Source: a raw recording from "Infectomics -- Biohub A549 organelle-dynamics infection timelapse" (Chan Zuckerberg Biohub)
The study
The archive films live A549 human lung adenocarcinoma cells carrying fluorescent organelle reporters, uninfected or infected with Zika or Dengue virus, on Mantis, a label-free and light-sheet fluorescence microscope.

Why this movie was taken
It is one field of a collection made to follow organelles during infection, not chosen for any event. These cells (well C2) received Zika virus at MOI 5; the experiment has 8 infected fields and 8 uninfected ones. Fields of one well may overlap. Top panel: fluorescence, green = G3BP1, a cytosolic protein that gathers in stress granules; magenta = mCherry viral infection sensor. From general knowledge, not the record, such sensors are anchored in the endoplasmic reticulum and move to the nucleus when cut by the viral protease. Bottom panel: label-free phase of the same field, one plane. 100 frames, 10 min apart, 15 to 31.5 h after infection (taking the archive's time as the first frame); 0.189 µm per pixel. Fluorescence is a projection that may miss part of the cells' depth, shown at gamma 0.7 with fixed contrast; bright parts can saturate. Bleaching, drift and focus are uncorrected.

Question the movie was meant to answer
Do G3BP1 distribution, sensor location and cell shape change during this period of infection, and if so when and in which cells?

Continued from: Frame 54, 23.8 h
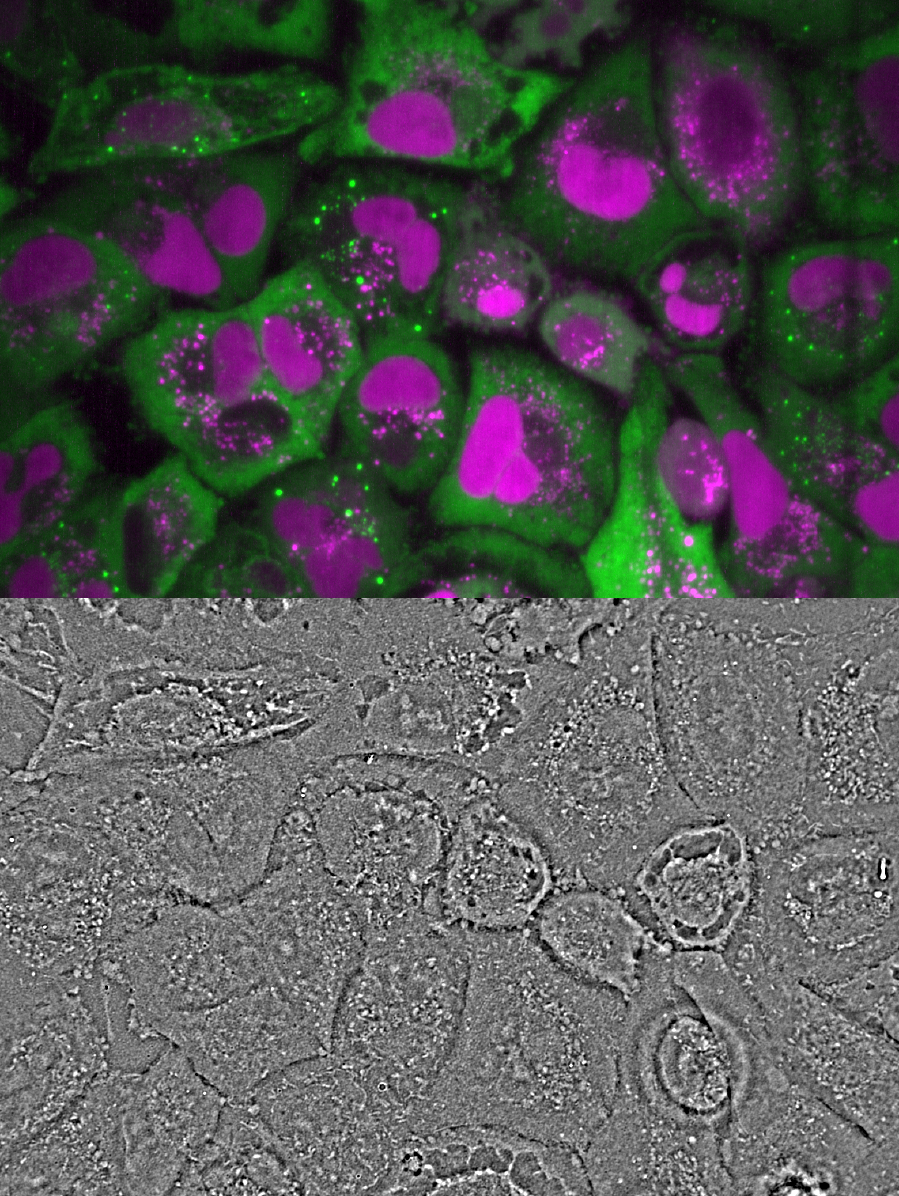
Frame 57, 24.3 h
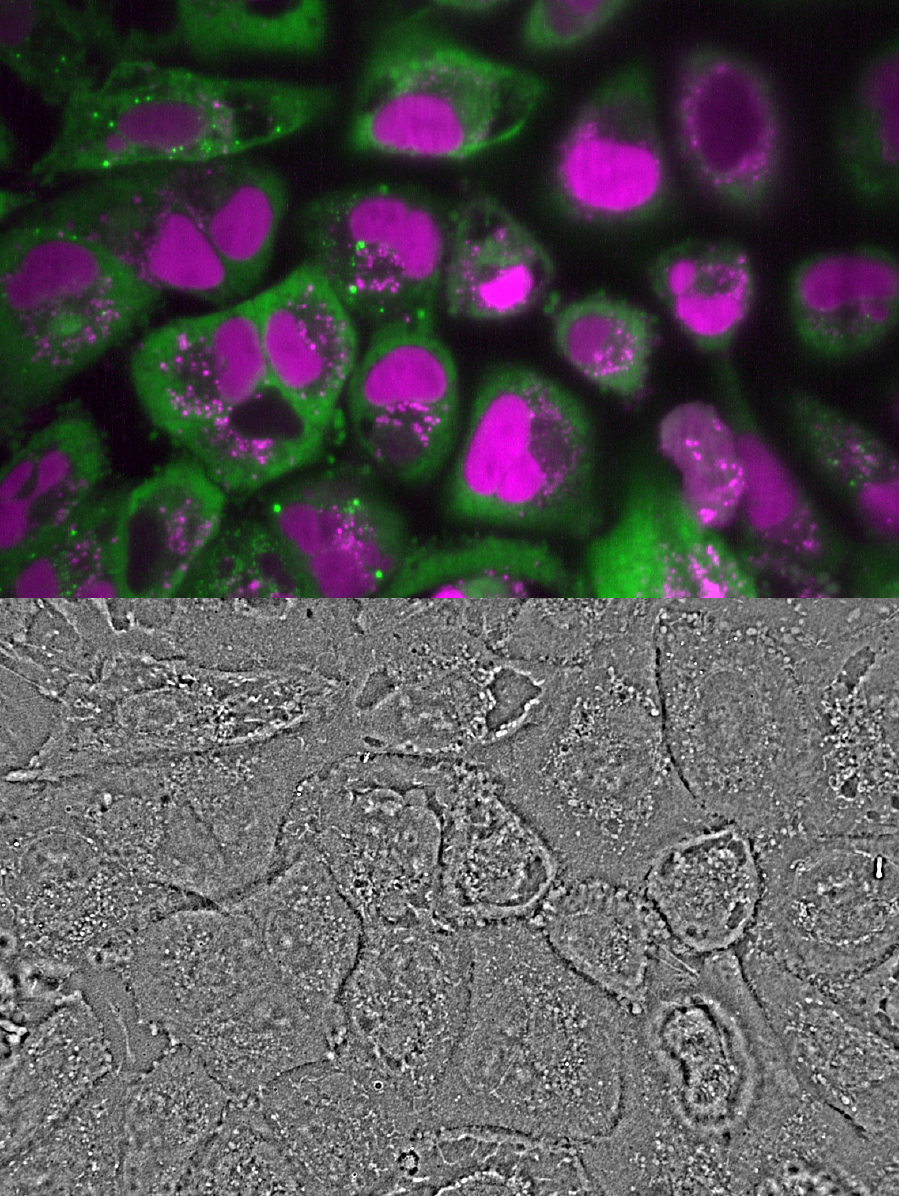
The lower-right sensor-positive cell is now probably in anaphase or early cytokinesis, which makes the early death I allowed at 23.8 h less likely. It stays compact through 24.2 h with mCherry spread throughout, then lengthens and narrows at the waist by 24.3 h. Neither separation nor rebuilt nuclei are visible yet.

The swollen spaces keep remodelling. In the bright top-centre cell, several small spaces at one end give way to one large compartment bordered by a thin rim of G3BP1, suggesting fusion of vacuoles, although fluid trapped between cell edges remains possible. The small round cell to the right of centre instead shrinks its peripheral spaces while keeping its sensor-filled nuclear lobes, so such swelling can partly reverse.

G3BP1 foci persist in the right-edge cell through 24.2 h. Their disappearance at 24.3 h cannot be read as dissolution, nor the narrowed cells as collapse: phase still shows spread cells, so the fluorescence depth probably shifted above their thin margins.

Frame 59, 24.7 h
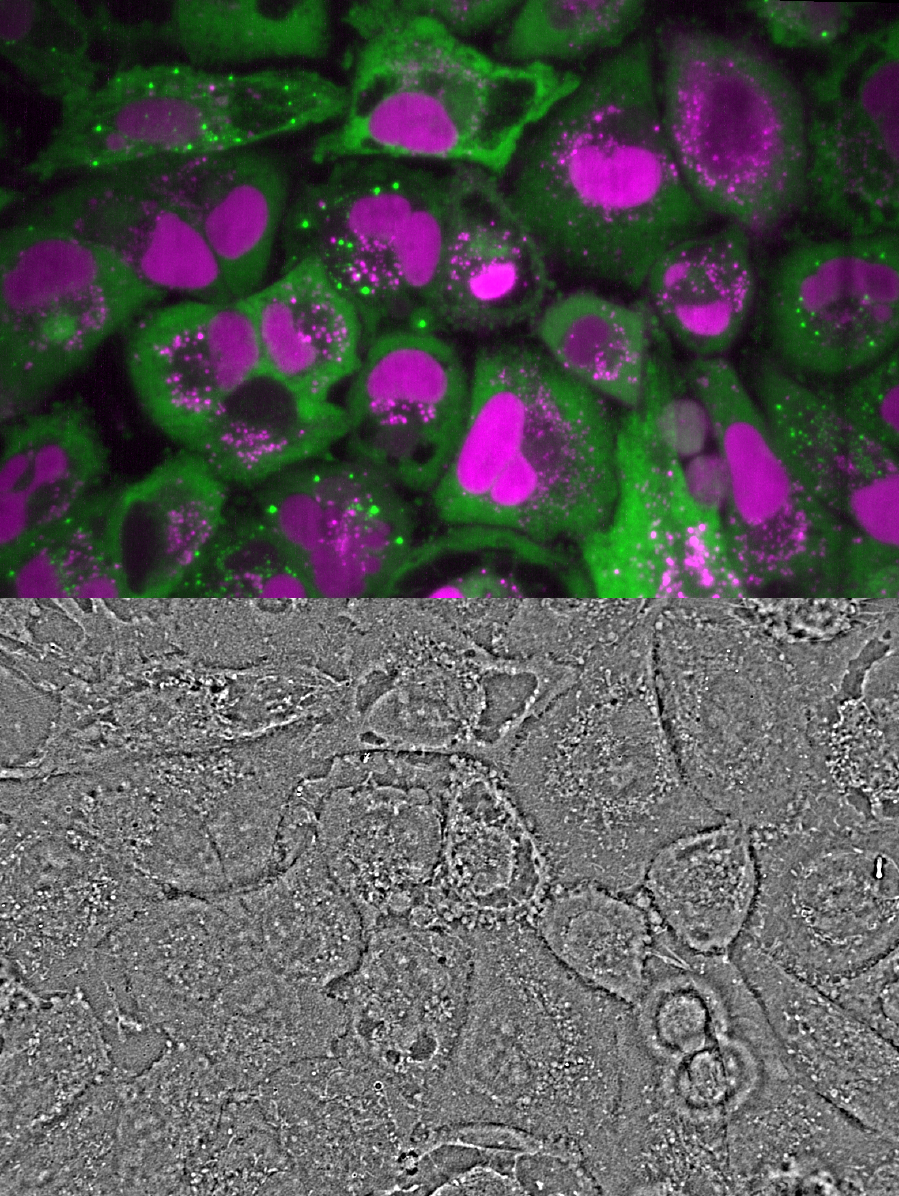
The lower-right sensor-positive cell completes its cleavage furrow, confirming division: the waist seen at 24.3 h becomes a cleft by 24.5 h, and two rounded daughters touch at 24.7 h. Their mCherry is still diffuse and dim, so nuclear import has not visibly resumed. As with the other dividing cells here, probable protease activity has not blocked mitosis.

The right-edge cells' G3BP1 foci come back into view, alongside the broad cytosol of their neighbours, as the fluorescence depth returns toward the cell base. This supports the view that the 24.3 h loss was not dissolution, though some foci may be newly assembled. Foci in the cell left of centre and the bottom-edge cell stay few and large, suggesting that translation remains restrained there.

The kidney-nucleus cell just below the centre now shows small rounded spaces at its lower margin in phase, with matching G3BP1 gaps, probably early vacuoles. The top-centre cell keeps its large compartment and remains attached.

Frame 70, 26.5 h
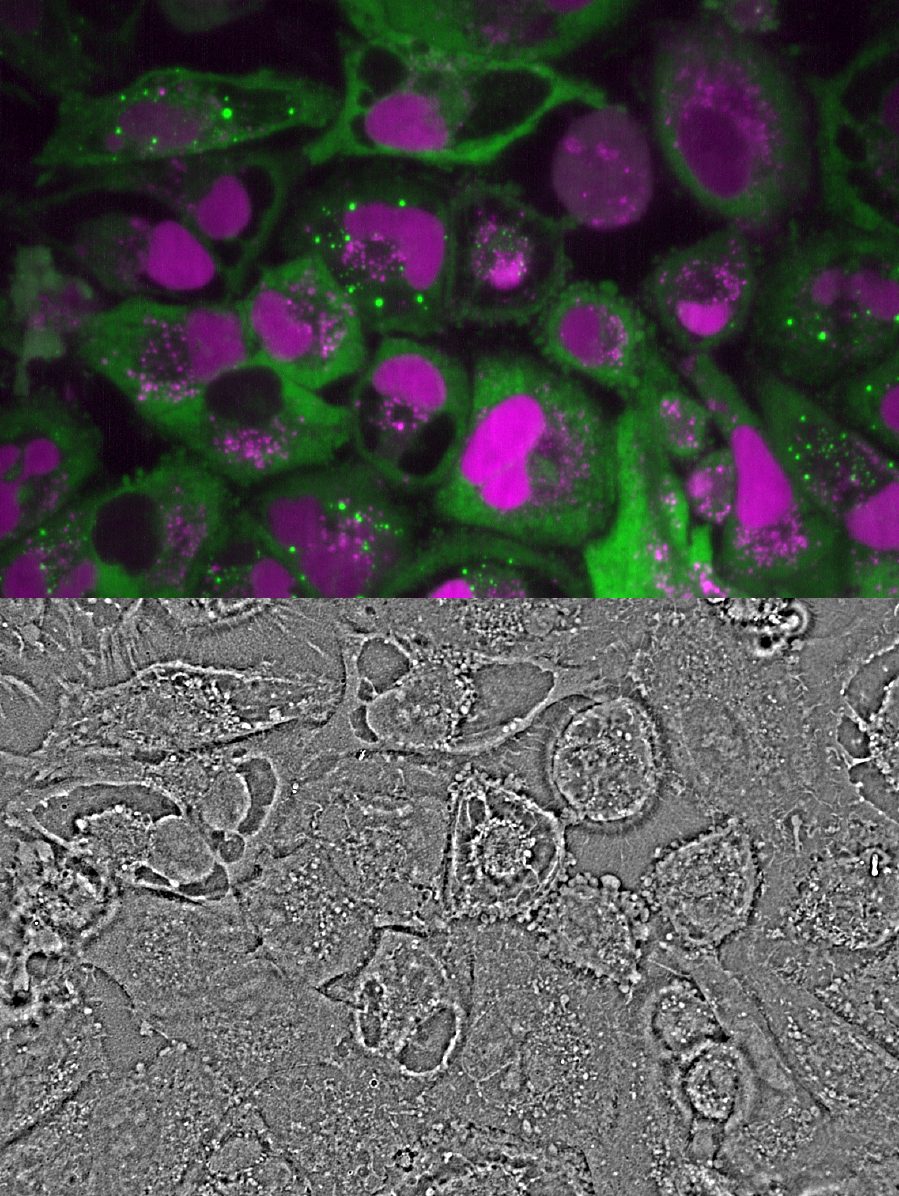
Vacuole-like swelling is now spreading and enlarging among sensor-positive cells. The two daughters of the 20.0 h division, at upper left, open peripheral spaces by 25.2 h, which enlarge until thin rims border the cells. In the kidney-nucleus cell below centre, the small spaces noted at 24.7 h give way to two large compartments, probably through fusion and fluid uptake. Nuclei in these cells keep their mCherry, so the swelling has not yet ruptured them. In the broad bottom-edge cell that had swelled since 23 h, G3BP1 foci appear by 25.2 h as its spaces shrink, repeating the order seen in other cells.

The left-edge cell probably dies: between 25.8 and 26.2 h it loses its nuclear mCherry and contracts into a rough, irregular body, ragged by 26.5 h, without the smooth rounding of mitosis. The small swollen daughter above centre dims in both nuclear mCherry and G3BP1 by 26.5 h but keeps its puncta and outline; strong swelling may have lifted it partly out of the imaged depth, or it may be failing. Its sister stays spread but covers its edge with small blebs.

The large sensor-bright cell right of top-centre opens its nucleus by 25.7 h and rounds smoothly by 26.2 h, favouring mitotic entry. Of the lower-right daughters, the lower one clearly reloads a nucleus with mCherry. Stress granules otherwise persist in the same cells.

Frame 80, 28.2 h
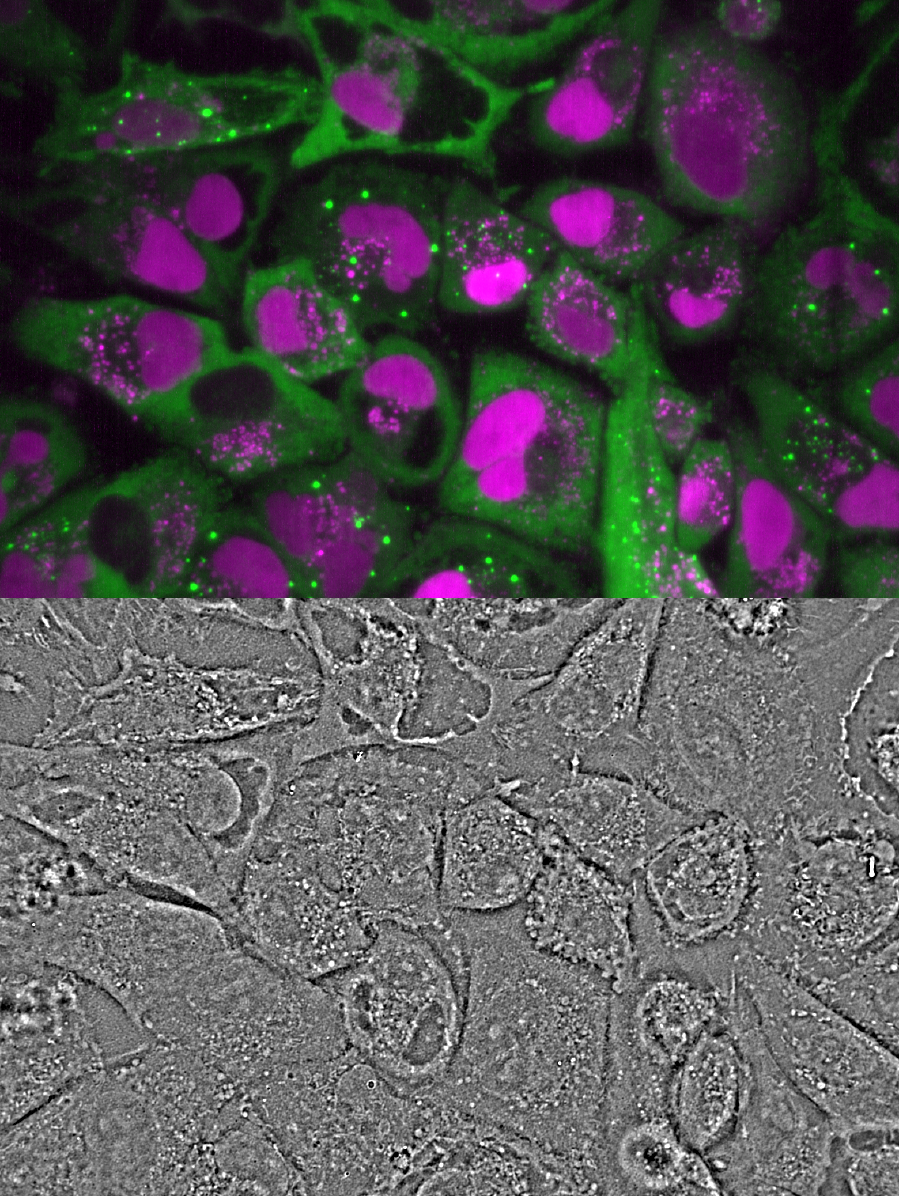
Swelling reverses in several cells, so it is not a committed step toward death here. The small daughter above centre closes its peripheral space between 27.3 and 27.7 h: G3BP1 refills its margin, now with several bright foci, and its nucleus is strongly mCherry-filled again. Of the two daughters at upper left, one loses nearly all its spaces by 28.2 h, probably as vacuoles shrink or trapped fluid drains, while its sister keeps a crescent beside the nucleus. The top-centre cell keeps its large compartment.

The rounded cell right of top-centre has divided by 26.8 h. Its daughters respread with mCherry still diffuse, then concentrate it in their nuclei by 27.7 h as import resumes, leaving G3BP1 in the cytosol. Beside them, the large upper-right cell, whose nucleus had stayed dim, begins to fill with mCherry from about 27.5 h without dividing, suggesting that its protease activity rises late.

The elongated G3BP1-rich cell at lower right shows many distinct foci from 26.8 h, probably newly assembled stress granules as translation stalls. The left-edge cell's death gains support: its ragged remnant loses its G3BP1 signal, and the nearer cell of the once-adjacent pair left of centre extends toward the gap as the two separate.

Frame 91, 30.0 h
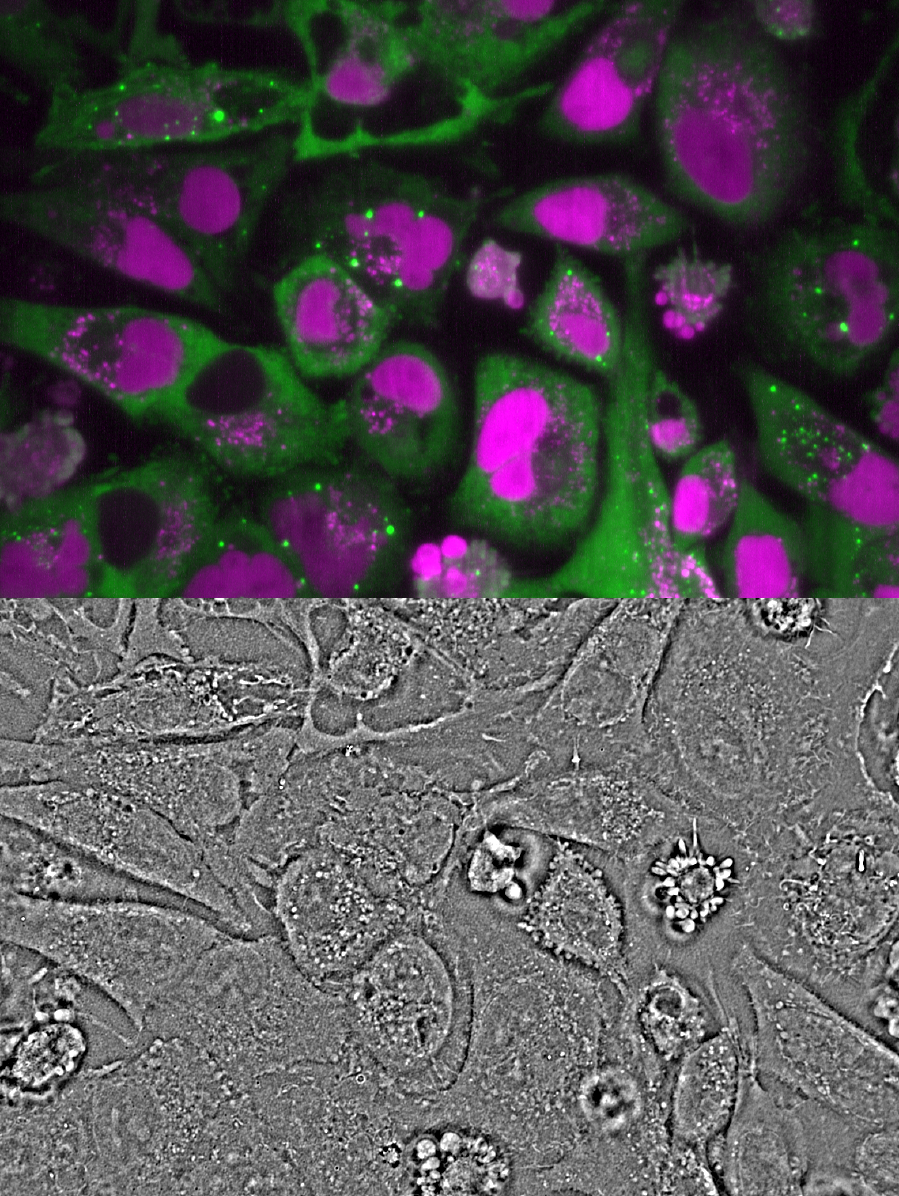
Several cells now die by what looks like apoptosis rather than mitosis. The small daughter above centre shrinks from 28.5 h, mixes its nuclear mCherry with G3BP1, then blebs and collapses, so its recovery at 28.2 h was only temporary. The broad bottom-edge cell, which had swelled and then carried foci, retracts at 28.7 h, and its mCherry-filled nucleus breaks into dense round bodies by 29.3 h. The notched-nucleus cell right of centre vacuolates at 29.2 to 29.3 h and is a blebbed remnant by 29.5 h. A second left-edge cell contracts into a blebbed body at 28.8 h, and one at the right edge shrivels by 30.0 h. No respreading daughters appear. Caspases probably drive this, perhaps triggered by ER stress or antiviral signalling.

Granules do not clearly predict death: two dying cells had foci, but the right-of-centre cell had no obvious ones, and the long-standing granule-bearing cells at the bottom edge, right edge and left of centre persist. The elongated lower-right cell loses most of its foci, suggesting translation restarts, while the kidney-nucleus cell below centre closes its large vacuole-like space. The large upper-right nucleus keeps gaining mCherry. mCherry-dark nuclei remain intact.

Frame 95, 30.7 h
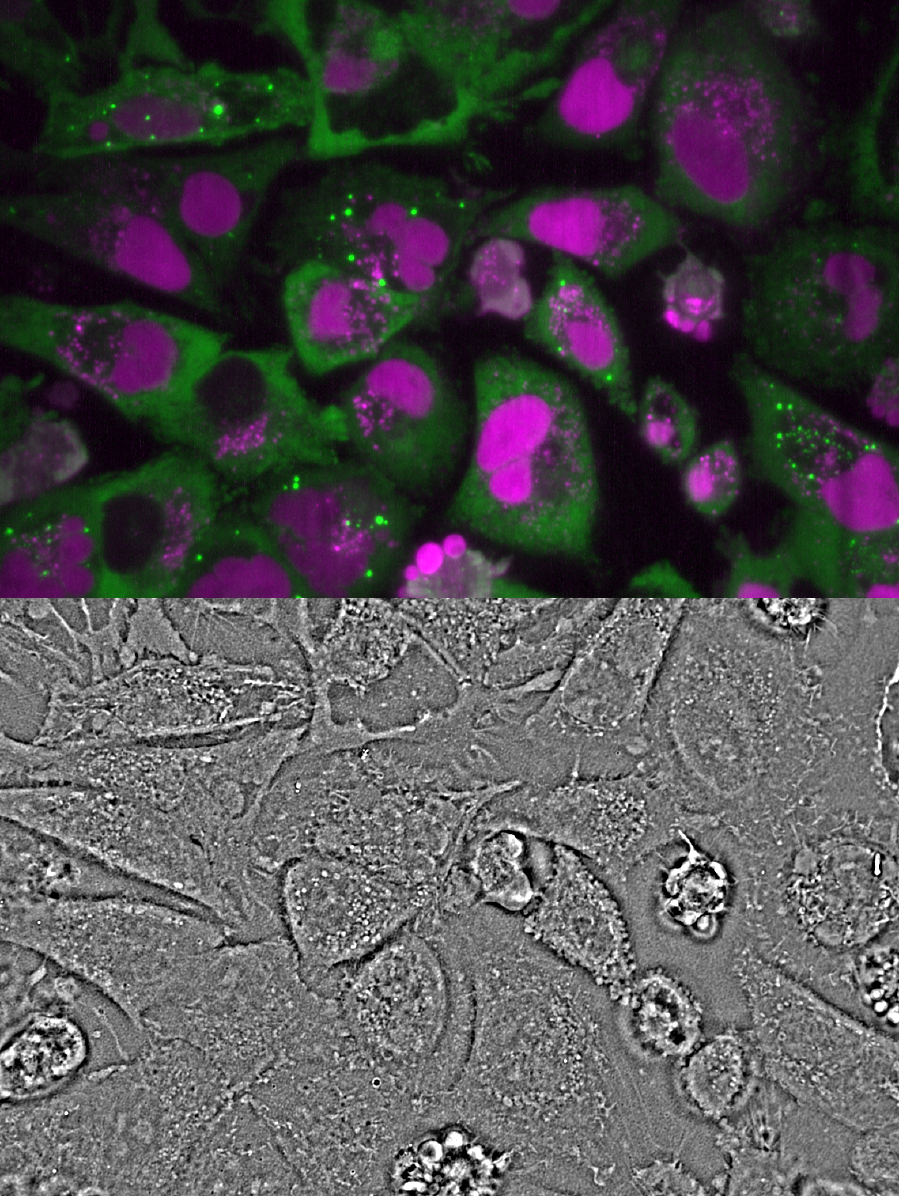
The elongated G3BP1-rich cell at lower right abruptly lets go of the sheet. Its long process still runs up between its neighbours at 30.3 h, but by 30.5 h it is gone, leaving small G3BP1-containing scraps. Recoil within 10 minutes suggests that adhesions failed under actomyosin tension; the cell mostly leaves the field, so retraction, detachment and death cannot be separated. A sensor-filled nucleus beside it shifts downward in the same step, perhaps pulled along. The spindle-shaped cell nearby then extends a frilled tip toward the gap.

The two small cells bordering the gap become compact: one shrinks its large vacuole-like space, and the other rounds as its nuclear mCherry dims and its boundary blurs. They may be starting to die, though lost tension could also shrink them.

G3BP1 foci fade in the right-edge lobed-nucleus cell, consistent with translation restarting, but persist in the granule-bearing cells near the centre and bottom. The apoptotic-looking remnants stay shrunken, with fewer blebs, and do not respread.

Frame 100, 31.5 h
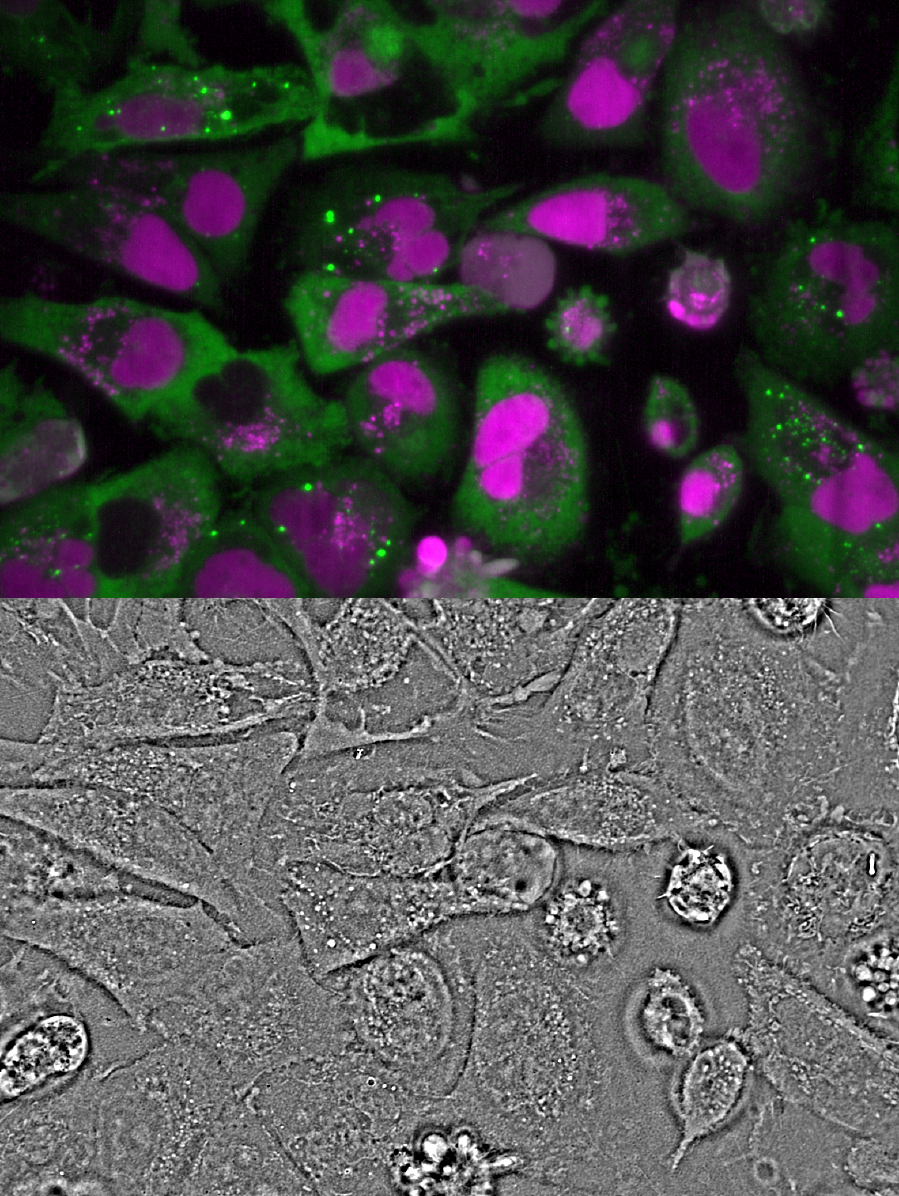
The spindle-shaped, sensor-positive cell right of centre dies abruptly, probably by apoptosis. It retracts its lower tip by 30.8 h, then within 10 minutes collapses into a small blebbed body with its nuclear boundary lost, as expected when actomyosin contraction outpaces adhesion. It held a few G3BP1 foci, but other granule-bearing cells survive, so granules still do not predict death.

Its dead sister above centre changes phase of death: its blebs vanish by 30.8 h, and it swells into a smooth, pale body with little phase contrast. This suggests secondary necrosis, in which a failing membrane admits water, though G3BP1 and mCherry have not fully leaked out. A living cell of the former pair left of centre, sensor-positive but without clear foci, meanwhile extends a process toward the opened space.

The lower small gap-border cell, which I thought might be dying at 30.7 h, instead refills its nucleus with mCherry and extends a tail by 31.5 h; its partner stays compact and vacuolated. A few G3BP1 foci return in the right-edge lobed-nucleus cell, suggesting renewed translational restraint.

